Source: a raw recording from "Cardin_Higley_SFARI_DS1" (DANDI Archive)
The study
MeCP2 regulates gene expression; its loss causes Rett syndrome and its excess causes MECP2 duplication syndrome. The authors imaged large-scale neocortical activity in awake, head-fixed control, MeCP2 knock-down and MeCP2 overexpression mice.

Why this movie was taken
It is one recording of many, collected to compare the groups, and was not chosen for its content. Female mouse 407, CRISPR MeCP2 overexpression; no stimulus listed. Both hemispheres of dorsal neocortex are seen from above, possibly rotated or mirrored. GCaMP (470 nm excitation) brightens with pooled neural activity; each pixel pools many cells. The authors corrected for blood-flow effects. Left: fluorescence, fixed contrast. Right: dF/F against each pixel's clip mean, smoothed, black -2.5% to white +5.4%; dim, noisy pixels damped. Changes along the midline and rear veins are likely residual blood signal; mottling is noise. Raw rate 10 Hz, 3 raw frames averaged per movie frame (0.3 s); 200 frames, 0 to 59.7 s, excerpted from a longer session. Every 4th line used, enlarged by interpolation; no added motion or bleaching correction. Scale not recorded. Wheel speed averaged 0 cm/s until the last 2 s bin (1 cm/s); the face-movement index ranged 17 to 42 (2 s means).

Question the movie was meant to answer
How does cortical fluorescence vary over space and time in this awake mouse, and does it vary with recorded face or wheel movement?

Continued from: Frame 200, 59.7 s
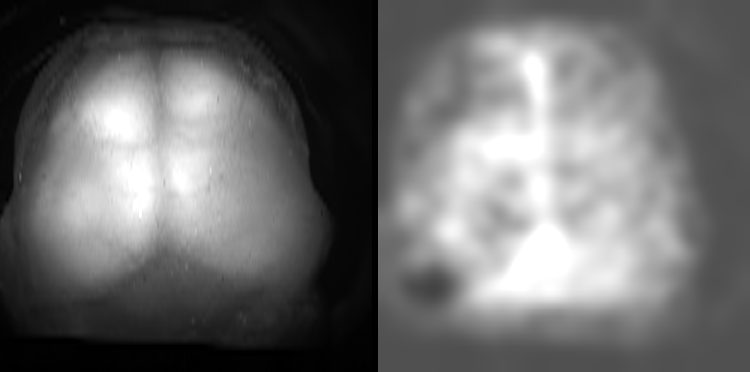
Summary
Thalamic, callosal and neuromodulatory inputs are known to coordinate distant cortical populations; GCaMP reports their pooled calcium, blurring fast firing. In this awake mouse, cortex mostly fluctuated within about 1% of its mean, in rises and lulls shared by both hemispheres, whose central regions rose and fell almost identically (correlation 0.96 before 56 s). Ongoing activity is likewise largely bilateral in other mice (PMC6510533). Brief activations came at 1.2 s, peaking at the posterolateral margins, at 2.7 s, and at 26.7 s, peaking in lateral cortex of the brighter hemisphere. A larger rise spread from paired central regions at 33.3 s to nearly all cortex at 34.2 s (1.8%), ended by 35.4 s and gave way to the deepest trough (-1.7%) at 36.9 s, with a second dip at 39.3 s. A modest rise at 43.8 to 44.1 s preceded a shallow lull lasting until about 52 s. The strongest activation began at 57.3 s, formed paired foci by 58.2 s (3.2% on average) and persisted to the end. The midline and rear veins often brightened or dimmed together with cortex, so blood contributes and these changes cannot all be read as firing; sideways tissue shift was too small to explain them, though movement in depth cannot be excluded.

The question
The movie answers this partly. It shows clearly that dF/F varies over space and time: medial cortex falls while anterolateral cortex does not (17.1 s), paired central regions rise while posterior patches lag (33.3 s), and both hemispheres dip (36.9 s) or brighten (59.7 s) together. Nearly all of these fluctuations occur with the wheel still, so running is not required. The largest activation starts about 0.7 s before the only 2 s bin with wheel movement (1 cm/s, from 58 s) and overlaps high face values (40 and 38), so it accompanies movement but does not establish cause. Face movement is only weakly related to cortex: across the thirty 2 s bins the correlation is 0.40, falling to 0.20, no longer distinguishable from chance, without the last two bins. High face values coincide with rises near 26.7 and 44.1 s and the lowest (17) with a lull, but values of 38 and 37 at 18 to 20 and 22 to 24 s accompany below-mean cortex, and the large 34.2 s rise occurs as the face quiets. One overexpressing animal says nothing about a MeCP2 effect; a control mouse of the same study shows a similar broad rise, paired foci and bright veins while walking.

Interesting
1. Cortex rises from 57.3 s, with more facial movement but before the wheel registers, and paired central-lateral foci follow at 57.9 to 58.2 s. Arousal may rise first, with limb somatosensory or motor populations joining for a postural shift or first step. Confidence is low to moderate: it is one event, and wheel and face are known only as 2 s averages. Aligning many wheel onsets with full-rate limb and face video, mapped areas and the control excitation channel would test it.

2. The 34.2 s rise and 36.9 s trough form the largest swing made with the wheel still, and the face index shows no increase during the rise. An internal change in thalamic or neuromodulatory drive could produce it; spontaneous vessel constriction and dilation is a strong alternative, since the veins change with it. Confidence in the sequence is high, in a neural cause low. Other rises are not followed by deeper dips than random moments, so this is no general rebound. Electrode recordings with simultaneous reflectance imaging and pupil size would separate these.

3. Shared activations differ between hemispheres at their lateral edges: the peak favours the dimmer hemisphere at 1.2 s and the brighter at 26.7 s. Local input may be added to shared drive. Confidence is low, because margins are dim and each event occurs once. Repeated events, a calcium-insensitive fluorophore and callosal silencing could test this.

